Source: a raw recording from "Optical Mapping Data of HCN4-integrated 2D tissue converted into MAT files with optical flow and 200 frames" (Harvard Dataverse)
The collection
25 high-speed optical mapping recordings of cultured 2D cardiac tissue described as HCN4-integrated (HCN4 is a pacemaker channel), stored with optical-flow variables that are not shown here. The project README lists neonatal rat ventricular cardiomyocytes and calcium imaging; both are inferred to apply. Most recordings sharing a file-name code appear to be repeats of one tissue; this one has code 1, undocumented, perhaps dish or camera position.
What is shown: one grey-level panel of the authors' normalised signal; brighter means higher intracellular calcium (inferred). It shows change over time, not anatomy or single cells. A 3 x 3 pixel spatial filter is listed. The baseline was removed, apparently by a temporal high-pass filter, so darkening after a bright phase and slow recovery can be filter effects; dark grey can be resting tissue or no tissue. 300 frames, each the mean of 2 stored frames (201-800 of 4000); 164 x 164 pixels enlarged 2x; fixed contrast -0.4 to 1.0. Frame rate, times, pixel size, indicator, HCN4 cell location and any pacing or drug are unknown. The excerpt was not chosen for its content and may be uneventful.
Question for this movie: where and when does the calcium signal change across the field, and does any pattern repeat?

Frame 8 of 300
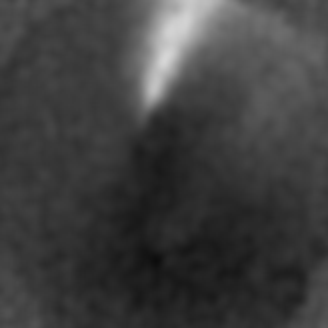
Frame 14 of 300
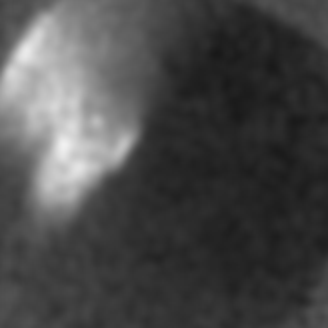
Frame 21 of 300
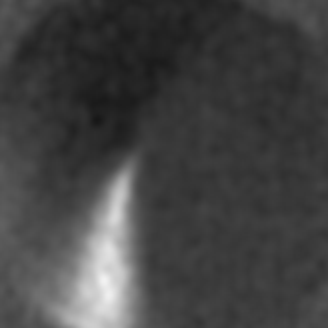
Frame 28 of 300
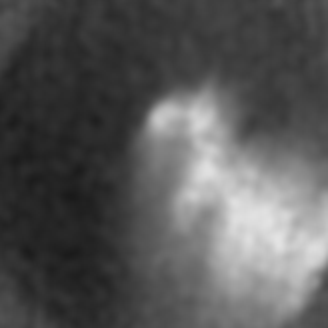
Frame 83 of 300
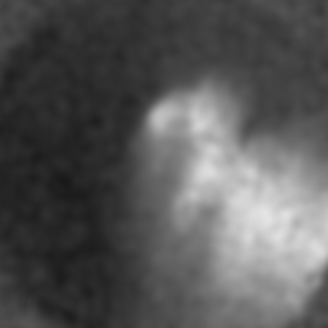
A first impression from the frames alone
Conduction stays blocked across the pivot line although the cells beyond it look recovered by calcium. Seen: at frames 14, 43, 69, 180, 206 and 257 excitation lies against the line with a sharp border, and cells beyond it stay quiet. The notes put activation on the two sides about half a turn apart (13-14 of 27.3 frames), with calcium clearly raised for only about 7 frames. The blocked cells have therefore had roughly twice the visible transient to recover. Established: pure refractory block needs tissue still refractory when the front arrives, and a wave with a wide excitable gap tends to cut across and shorten its path. Inference: either refractoriness far outlasts the filtered calcium signal, or side-to-side coupling or source-sink mismatch holds the line. The second option would be anisotropic re-entry, where cells are excitable but cannot be driven across the line.

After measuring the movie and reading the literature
Heart-cell wave turns around a movable block line
In one sheet of cultured heart cells a calcium wave circles a short line that it does not cross, although the cells beyond look mostly quiet again; in two of three other recordings of what appears to be the same sheet, waves pass normally through that place, so it is not a fixed scar, but why the wave cannot cross is untested.

First, what is missing. The claim that cells beyond the line could be excited but are not driven needs voltage or a premature stimulus. Neither exists here, and my attempt at a model failed to sustain a rotor.

What is seen: in recording 1221 a calcium wave rotates every 27.3 frames around a short oblique line that stays put. All 15 sampled positions on the line show block, and in 21 of 21 firings the far side shows no bump. Mid-line sides fire half a turn apart, with 0.06-frame scatter.

'Recovered by calcium' is only partly safe. The deposited signal is high-pass filtered. Recovery of 80% takes 6 to 9 frames, but 90% takes 7 to 14 depending on baseline and filter. So the cells are mostly recovered at half a turn, and 'twice the transient' is not robust. Filtering, pair averaging and blur can alter durations and dim the line; they cannot create 13-frame delays across 12-16 px. The excerpt covers about 11 turns, so longer behaviour is unknown.

The inference has a gap too. Any rotor pivoting on a line has sides half a turn apart at mid-line. Refractoriness of about 21-22 frames near the ends (17-18 in 1233) would suffice, and no shorter cycle than 23.2 frames was seen. Nothing here refutes ordinary refractory block.

The other three movies, inferred to be the same tissue, add most. Each has a rotor of the same sense around its own line. The 1221 site conducts at 15 of 15 positions in 1213 and in 1233, but is blocked at 14 of 15 in 1225. Only in 1213 does the wave truly cross it, at 43 degrees to the normal. The 1213 site conducts at 15 of 15 in all three others. So the block is functional, though 1221 and 1225 share a site and local weakness may favour it.

Conduction is anisotropic: a paired same-location test puts the fast axis at 52-55 degrees, ratio about 3. Three of four lines lie within 3 degrees of their recording's fast axis; 1213 is 14 degrees off. This fits anisotropic re-entry, and would also fit a refractory core in anisotropic tissue.

Functional line cores seen by calcium, fixed while they last and found elsewhere after restart, are reported in HL1-6 monolayers (PMC6004038); linear-core rotors are a standard class (PMC8494009). The record says nothing of it. This is a new case of a known kind, from one tissue. It says nothing about HCN4.

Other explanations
1. Fixed scar or poor coupling: against, sites conduct in other recordings. For a weaker version: 1221 and 1225 share most of a line site (14/15 and 11/15 positions blocked in the other), where apparent speed is only 1.4-1.7 px/frame, so local heterogeneity may favour this place. About 15%. 2. Pure refractory block, the ordinary linear-core rotor: for, half a turn at mid-line follows from geometry alone and the needed refractoriness is below the shortest cycle; against, only that calcium is mostly down, a weak proxy. About 55% as main cause. 3. Excitable line held by anisotropic source-sink mismatch: for, line close to the fast axis; cycles 27.3, 27.9, 23.2, 23.8 go with median speeds 11.3, 9.7, 13.9, 12.5 px/frame while D80 changes only 6.0, 6.3, 5.7, 5.8. Against: alignment is also expected of a refractory core in anisotropic tissue; one tissue, state or temperature may have changed; no stimulus. About 25%. 4. Filter shortens calcium: partly true; one-pole inversion does not take D80 past half a turn, but D90 reaches it, and another filter could do more. 5. Optical blur, 3 x 3 filter or pair averaging: explain low amplitude on the line in 1221, not delays between points 12-16 px apart or half-turn intervals of 13 frames.

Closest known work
Nearest: PMC6004038 (opened passages), HL1-6 atrial-cell monolayers, calcium mapping: re-entry cores are thin lines and/or groups of cells in functional block, fixed during a recording, never returning to the same location after a restart. Same: functional line core seen by calcium, stable, moves between episodes. Differs: microscopic scale, other cells; authors infer a persistently depolarised core; no alignment with a fast axis in the passages read. Left as new here: only the measured near-alignment of a relocating line with the fast axis, in one HCN4-integrated tissue. PMC8494009 (opened passages): conduction block lines and linear-core rotors, simulations and rabbit hearts; same geometry, other preparation and signal. PMC11351629 (opened passages): Fluo-4 spirals in neonatal rat monolayers; cites Bursac and Tung 2006 on functional re-entry in anisotropic monolayers, which I did not open and which may already hold the alignment. PMC6195347 (opened passages): spiral cores moved by optogenetics, rat atrial monolayers. PMC3564921 (opened passages): rotors in neonatal rat monolayers, voltage. PMC5554264 (opened passages): anisotropic neonatal rat culture model. No line core in the passages read of the last three.

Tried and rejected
Permanent barrier: not compatible with conduction at the 1221 site in 1213 and at the 1213 site in three recordings. Camera shift: best registration at zero. Core drift within recordings: at most 1 px. Anisotropy as a by-product of place or rotor geometry: paired same-location test still gives axis 52-55 deg. Filter inversion: D80 not stretched to half a turn, D90 about reached. A toy refractory-model simulation did not sustain a rotor (activity had died out at the end), so it tests nothing and is not used. A check returned no output; repeated as a check. Not possible here: voltage, premature stimulus, unfiltered calcium, frame rate.

